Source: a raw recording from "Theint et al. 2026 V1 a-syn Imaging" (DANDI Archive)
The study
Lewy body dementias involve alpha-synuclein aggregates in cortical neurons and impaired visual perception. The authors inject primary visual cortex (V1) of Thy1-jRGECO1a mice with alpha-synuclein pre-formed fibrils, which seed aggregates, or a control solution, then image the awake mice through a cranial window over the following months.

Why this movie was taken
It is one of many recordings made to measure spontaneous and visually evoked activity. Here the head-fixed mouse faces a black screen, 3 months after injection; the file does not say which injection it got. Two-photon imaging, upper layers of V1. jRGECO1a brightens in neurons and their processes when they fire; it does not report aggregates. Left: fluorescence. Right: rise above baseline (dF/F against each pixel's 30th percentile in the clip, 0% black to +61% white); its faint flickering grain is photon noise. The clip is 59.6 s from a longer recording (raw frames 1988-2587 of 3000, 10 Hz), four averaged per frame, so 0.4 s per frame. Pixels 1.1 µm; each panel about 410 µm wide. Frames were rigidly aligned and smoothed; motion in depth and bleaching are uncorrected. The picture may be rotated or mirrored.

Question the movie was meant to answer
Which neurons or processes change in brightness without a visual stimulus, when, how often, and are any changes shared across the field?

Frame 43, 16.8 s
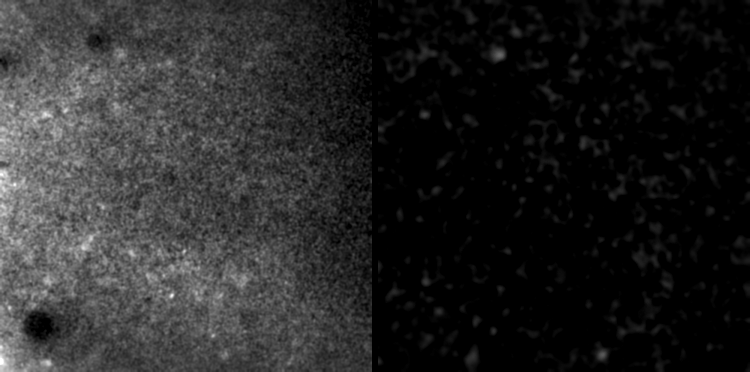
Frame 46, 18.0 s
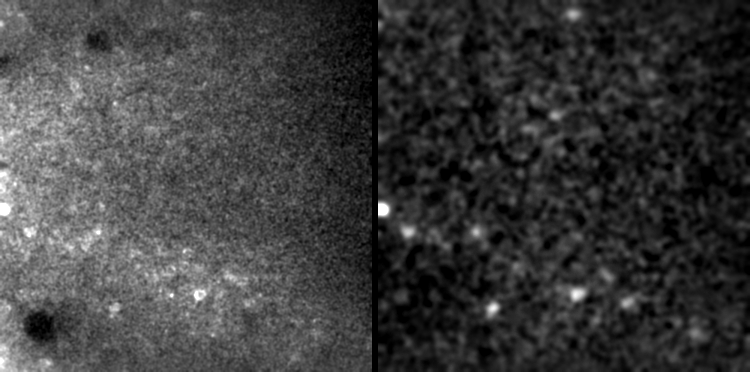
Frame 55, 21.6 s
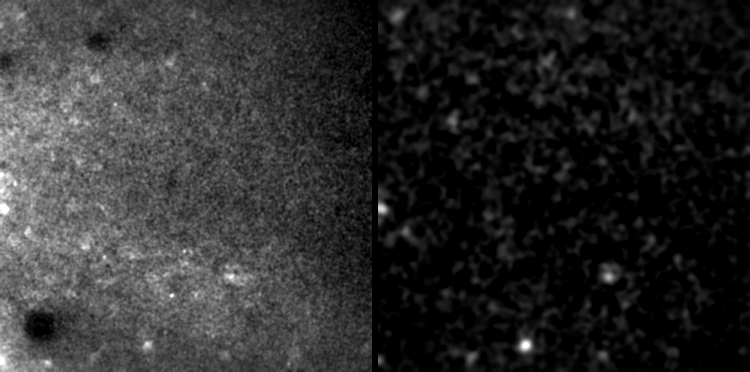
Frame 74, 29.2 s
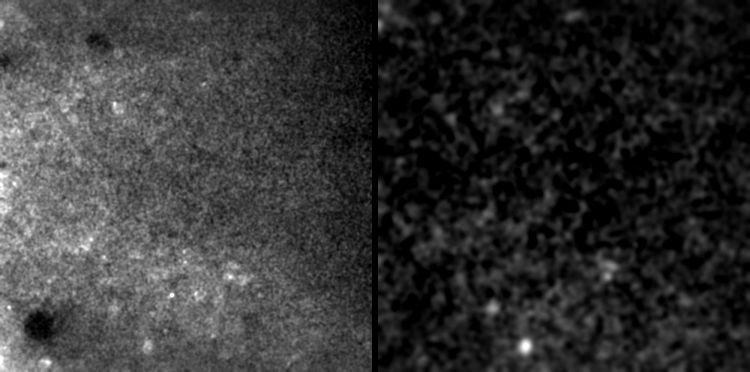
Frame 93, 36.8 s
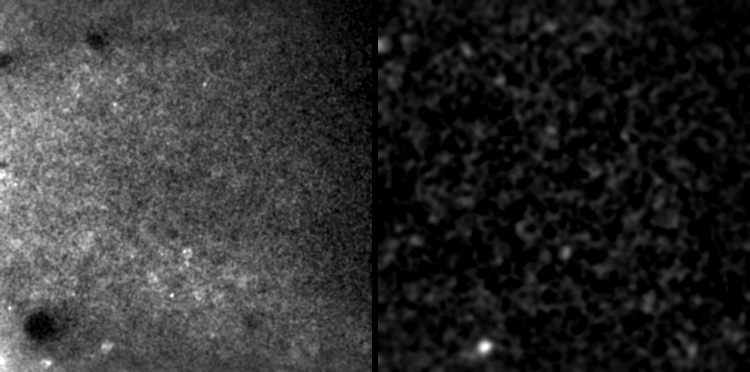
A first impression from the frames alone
The cell with the longest bouts tends to start them when the brain probably moves. Seen: the notes call movement credible near 16.8, 42.4 and 54.4-57.6 s, and this neuron's bouts start at 17.6, 42.4 and 54.0 s. Fine puncta also dim slightly at 48.4 s, during its 48.0 s bout. The 21.2 s bout has no noted focus loss. Known: arousal and locomotion strongly modulate mouse V1 neurons, some far more than others. Inference: this may be a movement- or arousal-driven neuron, so its 'spontaneous' bouts mark behavioural episodes. The rival is mechanical: a cell cut by the field border changes brightness whenever the brain shifts. Bouts staying near the top of the scale while other sources come and go favour firing, but the border position makes this the main caveat.

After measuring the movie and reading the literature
Longest-firing neuron may switch on during brain movement
In an awake mouse facing a black screen, the neuron with the longest bouts of activity tends to switch on near brief losses of image sharpness, in 6 of its 7 bouts by one measure but only 2 of 7 by a steadier one, and whether the animal was moving or aroused is untested because the file holds no record of its behaviour.

What would settle this is missing: running, pupil or face records, and the raw registration shifts. Whether the animal moved or became aroused is untested.

What is seen is one neuron at the left edge, active in 23% of frames, with the longest run among 41 sources. I count seven bouts after merging three re-crossings into the bouts before them. Its soma brightens in place (centre within about 1 px), and the displayed area was imaged at every applied shift. A border artefact is therefore unlikely. Depth motion is less fully excluded: sharpness stays somewhat low in most strong-bout frames, above average in only 4-5 of 14, and the last episode overlaps a real focus loss. Against it, the 48.0 s bout occurs in a sharp image, and only 6 of the other 40 sources rise at 54-56.8 s. Firing remains the better explanation.

The link with movement rests on two image proxies that disagree in strength. Eight small puncta dip within one frame of 6 of 7 bouts (chance 1.5, p=0.007), but that index is noisy, with split-half agreement of only 0.15. The steadier whole-field sharpness index dips near 2 of 7 (p=0.073), or 3 of 7 if global brightness is left in (p=0.033). In the same frame as onset it gives 1 of 7 (p=0.45), and several wider windows are not significant. Correlations exceed those of 131 neurons from five other movies on both indices (p=0.0003 and 0.013), and survive matching for activity; without the last episode the steadier index gives p=0.067. The reader's dips at 54.4-57 and 16.8 s hold up, 42.4 s holds on puncta only, and 48.4 s is not supported.

Nor is this cell special: it ranks first or fifth of 41 sources, tenth on the steadier index before 53 s, and 15-22% of sources pass the same bound. Pooled onsets do not cluster at dips in 0 of 5 other movies reaching significance, nor in this one (p=0.23). The same cell could not be followed to later sessions, whose fields differ. The idea was formed and tested on the same minute, one fifth of the recording.

If true, it is familiar biology. With running measured, 28% of excitatory V1 neurons respond to locomotion in darkness (PMC5030095), and correlations take either sign (PMC5946730). Depth motion is a known confound (PMC7318612). The source paper could not be opened, and its record contains no behaviour. Nothing new is established.

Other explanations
1. Chance alignment of a very active cell with few, noisy dips: about 40%. For: (b) counts, 60 s clip, post hoc windows. Against: p=0.014 or less with activity-matched surrogates (17 sources, only one close to this cell's duty).
2. Depth motion brings a bright soma into focus: about 12%. For: 54.4-57 s overlaps a long focus loss; in the 14 saturated-level bout frames mean sharpness is -0.5 (a) and -0.7 SD (b), above average in only 4-5; at 17.6-18.0 s (b) is -1.2 to -1.3 SD. Against: the deepest dip (54.4 s) goes with a mid-level value and 48.0 s with a bout in a sharp image; bouts decay over about 1-2 s; only 6 of the other 40 sources rise in 54-56.8 s.
3. Soma cut by the border, brightness tracks lateral shift: about 3%. The displayed area lies 8 raw px inside the frame and the largest applied shift was 6 (metadata), though single raw frames within an average could move further. Soma centre stays at x 4.5-5.5, y 208-210 in strong bouts; residual shift at most 0.6 px. Two steady structures nearby have on/off ratios 0.998 and 1.009, but four background patches rise 2.6-9.4%, most just above and below the soma: halo, neuropil or shared activity, unresolved.
4. Population event: other active cells correlate 0.34 with the cell. Compatible with arousal; not separable here.

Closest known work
PMC5030095 (Pakan 2016; passages opened), nearest: in mouse V1 with measured running, 28% of excitatory neurons were locomotion responsive in darkness, 47% with visual stimuli. Same: a minority of cells tied to behaviour without stimulus. Differs: running measured, GCaMP6f, no synuclein model. Left as new: nothing established, only one unblinded example without behaviour.
PMC5946730 (Dipoppa 2018; passages opened): pyramidal cells correlate with running with either sign, little net effect in darkness. Differs: behaviour measured, many cells.
PMC7318612 (Ryan 2020; passages opened): depth motion during running raises some V1 structures and lowers others; the main caveat. Differs: synaptic boutons.
PMC8643497 (passages opened): after striatal fibril injection, S1 neurons are more active during whisking. Differs: area, injection site, whisking measured; treatment is unknown here.

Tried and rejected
Earlier puncta indices: one in a check (16 puncta, including active cells) also dipped at 8.4 s with no bout; one in a check (contrast divided by background) fell whenever neuropil brightened, giving negative coupling in 36-89% of sources in all movies; both replaced. Circular-shift p values of 0.007 for correlation sit at the test's floor and are liberal; cross-movie surrogates were used. The bout-count p values in a check still use circular shifts. Whole-frame correlation peak rejected because active cells lower it. Lag analysis inconclusive (broad minimum, about 0 to 1.2 s after the dip). Same cell at 4 and 5 months: fields differ.
Processing: frames were averaged in fours before alignment, so fast motion appears as blur and onset order below 0.4 s is lost. Averaging and alignment cannot make one soma brighten in place for seconds; depth motion in a single plane could. The fixed contrast clips strong bouts. The excerpt is 600 of 3000 raw frames, so the association could be particular to it.

